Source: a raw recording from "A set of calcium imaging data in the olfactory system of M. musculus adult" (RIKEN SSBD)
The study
In vivo two-photon calcium imaging of the adult mouse olfactory system, from sensory neurons to mitral/tufted (M/T) cells. The collection compares activity during nasal airflow (natural breathing, artificial sniffing or continuous flow) and during odors at several dilutions.

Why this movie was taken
It is one of a series pairing benzaldehyde or valeraldehyde with periodic or continuous airflow. Here the labels indicate benzaldehyde 1:100 with continuous airflow; the odor itself may be pulsed. The signal is GCaMP (variant and genotype not recorded) in M/T cells of the olfactory bulb, inferred to be dendrites in glomeruli. Both panels show the same 509 x 24 µm strip, 0.66 µm per pixel. Top: fluorescence in gray, lightly smoothed. Bottom: dF/F against the mean of 47-52 s, with 4 µm blur: black no change, red +30%, yellow +80%, white +150% or more, blue -25%, cyan -50%. There are 207 frames, 0.106 s apart, each the mean of 3 scans, from 47.0 to 68.8 s of a 76 s recording. Stimulus times are not recorded; onset near 54 s is inferred from other sampled trials of the series. Motion, bleaching and detector offset are uncorrected. The recording was not selected for its content and may be uneventful.

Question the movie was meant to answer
Does M/T-cell fluorescence in this strip change around the odor period under continuous airflow, and if so where, when and in which direction?

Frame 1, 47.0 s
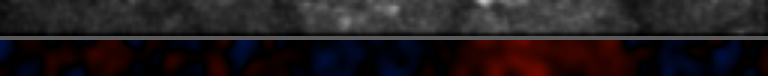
Mitral and tufted cells are the output neurons of the olfactory bulb. Each sends a primary dendrite into a single glomerulus, where its tuft receives glutamate from sensory axons that all express the same odorant receptor. Periglomerular and short-axon cells shape that input, and granule cells inhibit the lateral dendrites deeper down. GCaMP reports calcium entering the tufts during spikes and synaptic depolarisation, so it follows activity with a lag and blurs individual spikes. Sniffing normally delivers odor in pulses, and sensory neurons can also respond to airflow itself. Continuous flow removes much of that rhythm, so the experiment asks whether benzaldehyde still excites or suppresses these cells, and in which glomeruli.

No odor is expected yet, but the output cells are not entirely silent. The strip holds brighter neuropil patches separated by dimmer tissue, probably neighbouring glomeruli, though brightness also depends on GCaMP expression and focal depth. One patch, roughly 110-120 µm wide and so about the size of a large glomerulus or two small ones, sits about 5-10% above its own 47-52 s mean, while the adjacent bright patch is near its mean. That local difference suggests weak spontaneous or airflow-driven activity shared by tufts in one domain. The weak mottling elsewhere is within noise.

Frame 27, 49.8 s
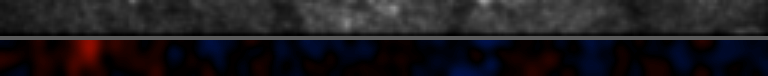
The tufts in the domain that was raised at the start did not hold that calcium: their signal is back near its mean within about 0.2 s, so this was a brief event rather than a steady state driven by constant airflow. The same domain rises again near 48.4 s, by a similar 5-10%, and is back by about 48.6 s. A recurrence in one patch fits short bursts shared by sister M/T cells, which receive the same sensory axons and are coupled within their glomerulus. The second rise is less specific, since most of the strip brightens slightly with it, so common drive or a small focus shift could contribute. Two rises are too few to show a breathing rhythm.

At 49.8 s a spot about 15-20 µm wide, in dim tissue far from that domain, reaches roughly +12-18% for a single frame. It could be one dendrite firing, but low baseline fluorescence inflates dF/F noise. The brighter glomerulus-like patch between them only fluctuates weakly. This is the variability any odor response must exceed.

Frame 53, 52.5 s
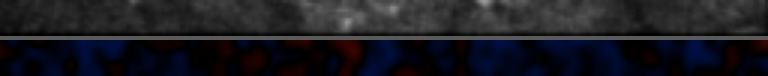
The output cells stay near baseline, and the tufts that rose twice earlier show no third clear burst. The small spot in dim tissue loses most of its signal by the next frame, is flat by 50.1 s and does not recur. A brief calcium transient in one dendrite could fade this fast, but so could noise in dim tissue, so the spot cannot be credited to a particular cell.

At 50.2 s both bright glomerulus-like patches sit slightly below their means, by about 3-5%, most clearly the one active earlier, and by 50.7 s they are mostly back. Inhibition from periglomerular cells could lower tuft calcium, but a small focus shift would also dim neighbouring patches together. The weak rise at 51.6 s, mainly in the dimmer tissue and toward the strip's ends, is equally short-lived.

At 52.5 s much of the strip is marginally below its mean, with no lasting local change. Steady airflow alone is therefore not holding any glomerulus in an obviously raised state just before the inferred odor onset.

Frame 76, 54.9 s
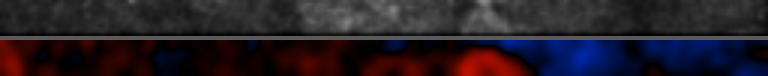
The tufts in the domain that was active at the start become restless again around the inferred odor onset, within the range of their earlier fluctuations. Their calcium rises weakly at 52.9 s, dips about 7% at 54.1 s, then reaches about +8% across the domain at 54.5 s, while the neighbouring brighter glomerulus stays near baseline. That resembles the rises at 47.0 and 48.4 s, so a spontaneous burst shared by sister M/T cells explains it as well as benzaldehyde does.

At 54.9 s something new begins. A compact, roughly triangular patch about 25 µm wide at the domain's edge climbs to about +20%, more than any earlier rise there, and is probably a separate small glomerulus or the exposed edge of one. The rest of the domain and the tissue beyond it fall to about -7 to -10%. The opposite directions argue against one common focus shift. The fall had already started at 54.8 s, before the compact patch rose, so inhibition driven by that patch is not needed to start it; a brief loss of ongoing input or a switch in airflow could do it. Suppression would need to persist in the same place to be convincing.

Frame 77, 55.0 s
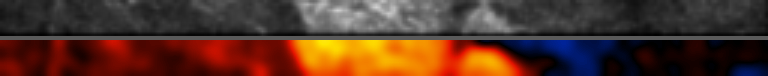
The output cells of the brighter glomerulus, quiet until now, fire together: calcium across its roughly 105 µm of tufts jumps from near baseline to about +45-75% within one 0.1 s frame. That far exceeds the earlier bursts and stops sharply at the patch's border, as expected if sister M/T cells share a surge of sensory input, with dendritic coupling probably helping to synchronise them. Timing fits benzaldehyde arriving, but the onset is inferred and one frame cannot show persistence.

The compact structure next to it climbs from about +20% to +55-65%, so its rise at 54.9 s was the start of this response, one frame ahead of the larger glomerulus. It is probably a separate small glomerulus rather than part of the restless domain, which does not follow it. Dimmer tissue on the other side gains only 10-25%, perhaps from out-of-focus light or weakly driven dendrites. Beyond the compact structure, part of the tissue stays around -10%; lateral inhibition is possible, but two frames cannot show a lasting effect.

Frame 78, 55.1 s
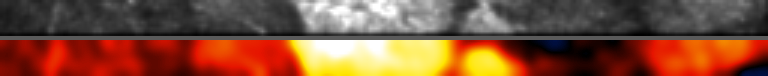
A second large group of output cells joins about 0.1 s after the first, so the input is now driving several separate domains. Tufts in a roughly 70 µm patch toward the far end of the strip jump from near baseline to about +40-50%. Tissue between them and the first glomerulus stays near baseline, so scattered light from that glomerulus cannot explain this. They probably belong to another glomerulus whose receptor responds more weakly or later to the odor; with GCaMP's lag and one-frame timing, the delay is only approximate.

The first glomerulus keeps climbing, to about +90-150%, and the compact structure beside it reaches about +80%, as calcium accumulates from continued firing. Dimmer tissue on the first glomerulus's other side rises to +30-40%, stronger than before but still possibly partly spillover. At the strip's near end, a wide stretch of dim tissue is also turning upward, to about +20%.

The tissue beyond the compact structure recovers from about -10% to near baseline, which weakens the case for sustained lateral inhibition there. Most of the formerly restless domain does not join the response.

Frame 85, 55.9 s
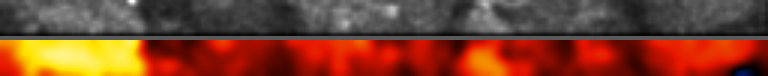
Odor-period activity has spread to another group of output cells, and it comes as bursts rather than a plateau. Tufts in a roughly 95 µm patch at the strip's near end jump from about +20% to above +150% at 55.2-55.3 s, just after the first glomerulus, then drop to about +25-30% by 55.8 s. They rise again to about +90% at 55.9 s.

The far patch and the compact structure also start a second burst, but earlier: after falling to about +30% and +45-50%, they reach about +50% and +65% at 55.8 s, while the near-end tufts are still at their trough. The restless domain gains only a weak +25% near 55.4 s.

The first glomerulus stays near its peak until 55.5 s and sinks to about +25% without refiring. Airflow or focus changes affecting all tufts alike cannot explain these mismatches. More likely each glomerulus has its own input timing and inhibition. In other mouse bulb recordings, glomeruli driven by the same odor receive glutamate with different latencies and durations (PMC8059884), so the sequence may be set at the sensory input, with local interneurons helping end the bursts.

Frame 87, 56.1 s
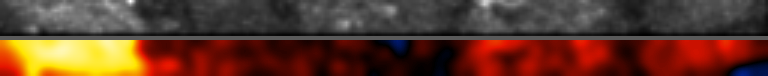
The near-end output cells complete a second burst while the other responding tufts lose calcium. Their tufts climb from about +90% at 55.9 s to roughly +130% at 56.0 s, then ease to about +95% at 56.1 s. This refiring is only slightly smaller than the first burst, so these M/T cells have adapted little. Renewed sensory input or release from inhibition could drive it, and steady airflow does not rule out pulsed odor or residual breathing.

The first glomerulus meanwhile falls from about +25% to near baseline, so it misses this pulse. Short-axon or granule cells could carry inhibition from the active group, but the fall had begun earlier, so waning input or local inhibition is enough. The compact structure drops from about +50% to +20%, and the far patch from +30% to +20%. Both had peaked at 55.8 s, about 0.2 s before the near-end tufts, so their decline now is the end of an earlier burst in the same pulse rather than a failure to respond.

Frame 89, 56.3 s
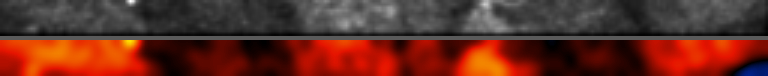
The first glomerulus's output cells become active again just as the near-end group winds down. Their tufts go from near baseline at 56.2 s to about +20-30% in one frame, across most of the original territory, while the compact structure rises from about +25% to +50%. The far patch gains slightly, to roughly +30%. These three domains also rose close together at 54.9-55.1 s, ahead of the near-end tufts, so they may be receiving another pulse of shared input that reaches each glomerulus with its own delay; a single frame cannot show whether it will build.

The near-end tufts fall from about +95% to +40% over 0.2 s, probably as firing stops and calcium is cleared. Their decline could release the first glomerulus from lateral inhibition, but separately timed input explains the alternation equally well. The restless domain shows no response of its own, staying below about +10%.

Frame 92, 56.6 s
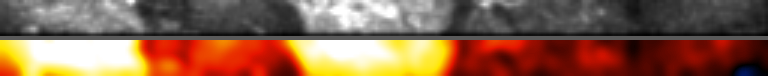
The rise at 56.3 s was the start of a full second burst, not a weaker pulse. The first glomerulus's output cells reach about +80% at 56.4 s, and much of their territory exceeds +120% by 56.5 s. The near-end tufts, still at about +35% at 56.4 s, then jump to around +150% in one frame. Both groups stay high at 56.6 s, which weakens the idea that they alternate by inhibiting each other.

The first glomerulus leads again, as at 55.0 s, but it has burst twice while the near-end group has burst three times, about 0.6 s apart. Shared rhythmic input, perhaps residual breathing or pulsed odor, could drive both, with the first glomerulus missing a cycle.

The compact structure and far patch join this third pulse too, but early: they peak at about +60% and +40% at 56.4 s and are already down to roughly +15% as the others peak. Different receptor types can deliver input at different delays after the same pulse. Dim tissue next to the near-end group reaches +30-40%, rising and falling with it, which fits spillover or local dendrites of the same cells.

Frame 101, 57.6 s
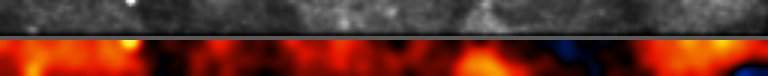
The near-end glomerulus's output cells fire a fourth burst about 0.6 s after the third: their tufts fall to about +40% by 56.9 s, exceed +150% at 57.1 s, and are back near +40% at 57.6 s. This regularity favours rhythmic drive, perhaps residual breathing or pulsed odor, over irregular firing.

The first glomerulus joins this cycle only faintly. Its calcium dips to about +75% at 56.9 s, recovers to about +85% at 57.0-57.1 s and then sinks to about +20%. After a strong first burst, a missed second and a strong third, a faint fourth suggests that its recovery outlasts one cycle. Inhibition by local interneurons or depressed transmitter release could do this, though weaker sensory input would also do.

The far patch and compact structure keep the same rhythm but run about 0.2 s ahead of the near-end tufts, peaking at roughly +40% and +50% at 56.9 s and again at 57.6 s. These are early responders to each pulse rather than cells released between bursts. The compact structure brightens with a similar triangular outline each time, as expected if the same tufts fill with calcium.

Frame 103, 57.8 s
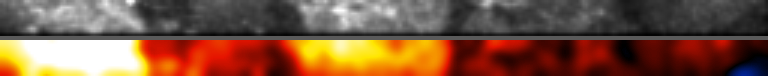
The first glomerulus's output cells burst again in step with the near-end group, after barely joining the previous cycle. Their tufts climb from about +20% to +45% at 57.7 s and about +70% at 57.8 s, while the near-end tufts pass +150% in a fifth burst, again about 0.6 s after the last. Both rises are first evident in the same frame, so the first glomerulus no longer clearly leads.

Its strong bursts so far, at 55.2, 56.6 and now 57.8 s, are weakening, while the near-end bursts hold nearly constant height. That supports shared rhythmic drive with a glomerulus-specific gain. Recovery in this glomerulus may outlast one cycle: GABA acting on sensory terminals or tufts, or depleted transmitter release, could do this. In other mouse recordings, successive inhalations can bring adapting or facilitating glutamate input (PMC8059884).

The far patch and compact structure drop to about +15% as the other two rise, having peaked at 57.6 s. They therefore still lead each pulse by about 0.2 s, which could reflect receptor-specific input timing.

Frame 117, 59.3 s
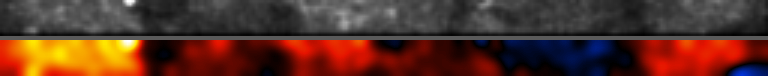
Shared rhythmic drive still best explains these output cells' activity, and the first glomerulus now follows it. The near-end tufts peak near +155-160% at 58.4 and 58.9 s, with falls to about +40-50% at 58.2 and 58.7 s and +60% at 59.3 s. The first glomerulus peaks at about +75% at 57.9 s, drops to +40% at 58.1 s, refires to +80% at 58.4 s, falls to +30% at 58.7 s, refires to about +55% at 58.9 s and sinks to +15% by 59.3 s.

Its bursts therefore come every 0.6 s, with uneven size: the early pattern of a missed and then a faint response has faded. Recovery of release or a shift in local inhibition could restore the missing responses, while cycle-to-cycle input could set their strength.

The far patch keeps its lead of about 0.2 s, reaching about +45% at 58.2 and 58.7 s, and starts up again at 59.3 s. The compact structure follows the same timing, at +45% and then +35%. The formerly restless domain stays within a few percent of baseline, so there is no sign of lasting inhibition there.

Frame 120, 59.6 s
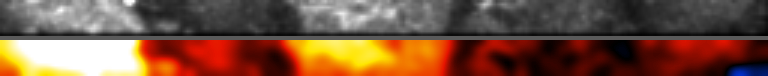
The output cells of the first and near-end glomeruli fire another shared burst, so the 0.6 s drive continues cycle by cycle. The first glomerulus's tufts bottom out near +10% at 59.4 s, then reach about +40% at 59.5 s and +65% at 59.6 s. The near-end tufts turn upward in the same frame, from about +40% to beyond +150%. Firing of the first glomerulus on consecutive cycles rules out a fixed recovery time longer than one cycle; changing sensory input or a drifting balance of inhibition fits better.

The far patch peaks at about +55% at 59.4 s, as the other two reach their trough, and sinks to about +15% as they fire. The compact structure does the same, from about +40% to +13%. Both therefore still run about 0.2 s ahead, roughly a third of a cycle. Their tufts keep fluorescing in the same place at each rise, and no rhythmic sideways movement of the tissue large enough to mimic this is evident, so the offset probably belongs to the cells.

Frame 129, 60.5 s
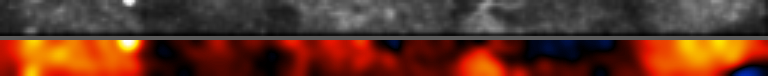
The first glomerulus's output cells keep following every cycle, so shared rhythmic drive remains the best account. Their tufts peak near +70% at 59.7 s, fall to about +25% at 60.0 s, recover to +60% at 60.2 s and sink to about +15% at 60.5 s. The near-end tufts move with them, from above +150% to about +45-50% and back, about 0.6 s apart. This suits pulses of odor reaching the nose, or breathing-like modulation of a steady odor, though neither is recorded.

The far patch again peaks first, at about +50% at 60.0 s and +55% at 60.5 s, some of its strongest rises, and falls to +12% while the other groups fire. The compact structure keeps step with it. Sensory neurons of these glomeruli may respond sooner in each pulse; inhibition from the larger groups could help end the response but need not set its timing.

The same fine dendritic pattern persists in the first glomerulus as it brightens and dims, so movement explains little there. The restless domain stays near baseline in both phases and offers no inhibitory pattern.

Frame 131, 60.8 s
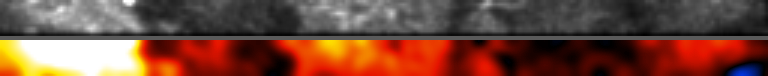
The output cells of the near-end and first glomeruli fire another shared burst, the tenth for the near-end group and about 0.6 s after the last, so the rhythmic drive continues. Both stay at their trough through 60.7 s, then rise within one frame: near-end tufts from about +50% to beyond +150%, first-glomerulus tufts from about +15% to +40%. The first glomerulus therefore still follows every cycle, though less strongly so far.

The far patch holds about +50% until 60.7 s and drops to about +25% as they fire; the compact structure falls with it, from about +40% to +20%. Lateral inhibition could contribute, but input that arrives and ends earlier in each pulse is enough. Falls of nearly half within one frame also occur in the other groups, so this speed is within what the indicator shows here.

In dim tissue just beyond the near-end border, a small spot brightens along with the burst, probably a local dendrite of the same group or light from it, since this tissue has followed every near-end burst. The restless domain stays near baseline.

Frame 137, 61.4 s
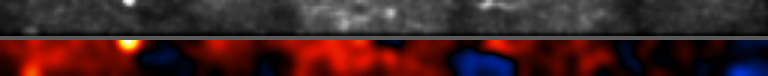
The output cells lose their calcium together without the next burst, so the rhythmic drive is probably ending. The near-end tufts stay at about +150% until 60.9 s, then decline smoothly to about +65% at 61.1 s and +20% at 61.4 s, well below their recent +45-50% troughs. This looks like clearance after firing stops. The first glomerulus builds to about +80-85% at 61.0-61.1 s before sinking to roughly +20%, so its drive or inhibition still has separate timing.

The far patch falls from about +25% to near baseline and makes no rise at 61.2 s, when its next early burst was due. Loss in all groups suits odor withdrawal better than mutual inhibition, but offset is unrecorded and a paused breath could do the same.

The compact structure drops below its pre-odor level, to about -10%. Post-burst inhibition or loss of ongoing input could do this. The tissue has also slid slowly by about 2 µm since the odor response began, so the sharp process beside it and a bright spot at the near-end border, at the strip's edge, have shifted relative to the imaged strip; that spot's signal is better read as a bright structure moving in than as slow calcium clearance.

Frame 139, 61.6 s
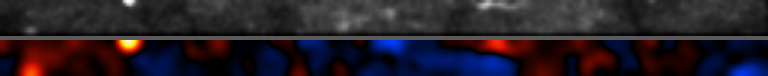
The output cells in the first glomerulus have now returned to rest: their calcium falls from about +20% to near baseline by 61.5 s, then slightly below it at 61.6 s. The near-end tufts fade more gradually, to about +10%, and the far patch stays near baseline. The next near-end burst was due around 61.4 s and has not come, which strengthens the case that drive has stopped, though a missed or longer breath still fits.

A shallow dip, about -10 to -19%, covers the compact structure and parts of the adjoining half of the first glomerulus. Inhibition outlasting the odor input, or reduced sensory input, could hold these tufts below their pre-odor level. Slow sideways drift of the tissue has stopped changing much by now and cannot by itself produce a patch-wide loss in the compact structure, so a physiological dip there is plausible; a change in depth remains possible.

The compact spot at the near-end border stays bright with no clear decay, as expected of a structure that has moved into the strip, though continued firing in one cell is not excluded.

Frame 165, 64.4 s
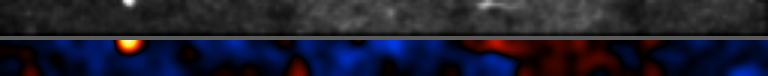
The output cells stay silent for nearly 3 s, so the rhythmic drive has most likely ended. The near-end tufts keep losing calcium until most sit slightly below their pre-odor level, and neither the first glomerulus nor the far patch fires. Calcium never fell this low between the near-end bursts, so a hidden run of similar bursts is unlikely. A merely longer breath is now a weak explanation; odor withdrawal fits better.

The first glomerulus dips to about -12% at 62.0 and 63.4 s but is near baseline at 62.6 s, so the dip is not steady; a weak residual event or small depth shifts could interrupt it. The compact structure stays about 10-13% below its pre-odor level. The same patch dips after benzaldehyde in two companion trials, one of them with little tissue drift, so post-odor suppression of its tufts is a reasonable reading, whether by inhibition or by loss of ongoing sensory drive.

A small spot inside the near-end territory fades gradually from about +50% to +10%, consistent with slow calcium clearance. The border spot fades only slightly, which fits a bright structure carried into the strip by drift better than lingering calcium.

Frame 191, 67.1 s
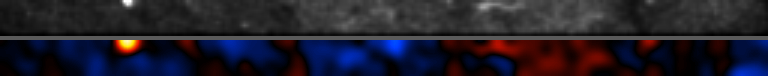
The output cells stay at rest for another 2.7 s: none of the responding groups shows a burst. The near-end tufts remain slightly below their pre-odor level and the far patch close to it, adding to the case that odor-driven input has ended.

The compact structure now recovers, from about -9% to within a few percent of its pre-odor level by 67 s. A dip that fades over about 6 s is what transient post-odor suppression would do, and a fixed change of position would not. Slow recovery of inhibition or of ongoing sensory drive could set that pace; a blood-volume change after activity is another possibility.

The first glomerulus instead stays about 6-13% below its mean, deepest at two fixed points that were bright structures before the odor, and the formerly restless domain sits weakly raised, about +5-10%. Lingering inhibition in one and low tonic firing in the other could produce this, but these stable offsets fit the tissue's new position or depth better. Bleaching alone would not raise the second domain. The border spot still shows no decay.

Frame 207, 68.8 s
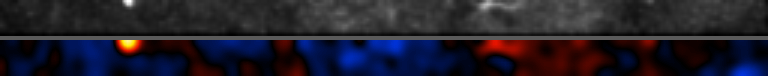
The output cells stay at rest to the end: no responding group bursts, now more than 7 s after their calcium fell. The first glomerulus remains about 6-11% below its mean, with the same two low points, and the formerly restless domain stays about 5-10% raised. This fixed pattern fits a lasting change of tissue position better than changing synaptic activity. The compact structure is back near its pre-odor level.

Over the whole recording, M/T-cell calcium rises from about 54.9 s and returns to rest by about 61.5 s. The near-end group bursts ten times, about 0.6 s apart. The compact structure and the far patch follow the same ten pulses about 0.2 s earlier. The first glomerulus bursts strongly, misses the second pulse, answers the third strongly and the fourth faintly, and then follows every one. Excitation is clear. The compact structure's dip after the bursts, fading over about 7 s, is the one credible candidate for suppression. Odor arriving in pulses is the likeliest cause of the rhythm, but stimulus and breathing times are missing, so this cannot be proved.

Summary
Each mitral/tufted (M/T) cell sends a dendritic tuft into one glomerulus, where sensory axons excite it and local interneurons shape its firing; GCaMP reports the resulting calcium. From 47 to 54.8 s these output cells stay near baseline, apart from brief fluctuations of about 5-10% in one domain.

From 54.9 s, groups of tufts join in sequence over about 0.3 s: a compact patch, the large first glomerulus beside it (about +90-150% by 55.1 s), a far patch (+40-50%) and the near-end glomerulus (about +150%). The near-end cells then burst ten times, about every 0.6 s. The compact and far patches follow the same pulses about 0.2 s earlier. The first glomerulus misses the second pulse, barely answers the fourth, and follows every later one. Shared pulsed input, with timing and gain specific to each glomerulus, probably drives this.

After the last burst at 60.8-60.9 s the bursting stops. Calcium falls to near rest by about 61.6 s, and no group bursts again up to 68.8 s. The compact patch dips about 10-13% below its pre-odor level and recovers over about 7 s. Other late offsets stay fixed and fit a slow 2-3 µm shift of the tissue.

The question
Yes. M/T-cell calcium rises during the inferred odor period, from 54.9 to about 61.5 s, in four glomerulus-like patches. The 55.1 s frame shows the first, compact and far patches active against the quiet pattern at 47.0 s; 57.6 s shows the early far and compact patches high while the first is low; 60.8 s shows the near-end and first patches firing together; 68.8 s shows rest.

The main direction is excitation. The compact patch's dip after the odor is a credible candidate for suppression: it survives alignment for tissue shift, recovers, and recurs after benzaldehyde in two companion trials, one with little drift. A blood-volume or depth change is not excluded.

A repeat trial with the same labels gives the same patches and burst pattern, so the response is reproducible. Benzaldehyde as the cause still rests on the labels: stimulus and breathing times are missing and no blank was available.

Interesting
First, output cells burst every 0.6 s despite the airflow labelled continuous. This rhythm is essentially absent before and after the odor here, whereas trials labelled periodic airflow show it in the far patch even without odor. Odor delivered in pulses, or a steady odor modulated by residual breathing, could pace the cells; the same 0.6 s interval in the companion trials favours pulses. Recording odor concentration and respiration would decide.

Second, the far and compact patches lead the near-end tufts by about 0.2 s, a third of a cycle. In valeraldehyde trials with continuous airflow these leads disappear, so the phase may carry odor identity. Other work finds input latencies specific to glomerulus and odor (PMC8059884). Rhythmic sideways movement is under about 0.1 µm, too small to explain it. Imaging sensory terminals alongside tufts would test whether the lead is inherited from the input.

Third, the first glomerulus's strong, missed, strong, faint sequence repeats in both companion benzaldehyde trials. Random input variation is therefore unlikely. Slow recovery from inhibition of sensory terminals, or depressed transmitter release, could produce it, though a reproducible input pattern could too. Varying the odor pulse rate with and without GABA-B block would separate these.

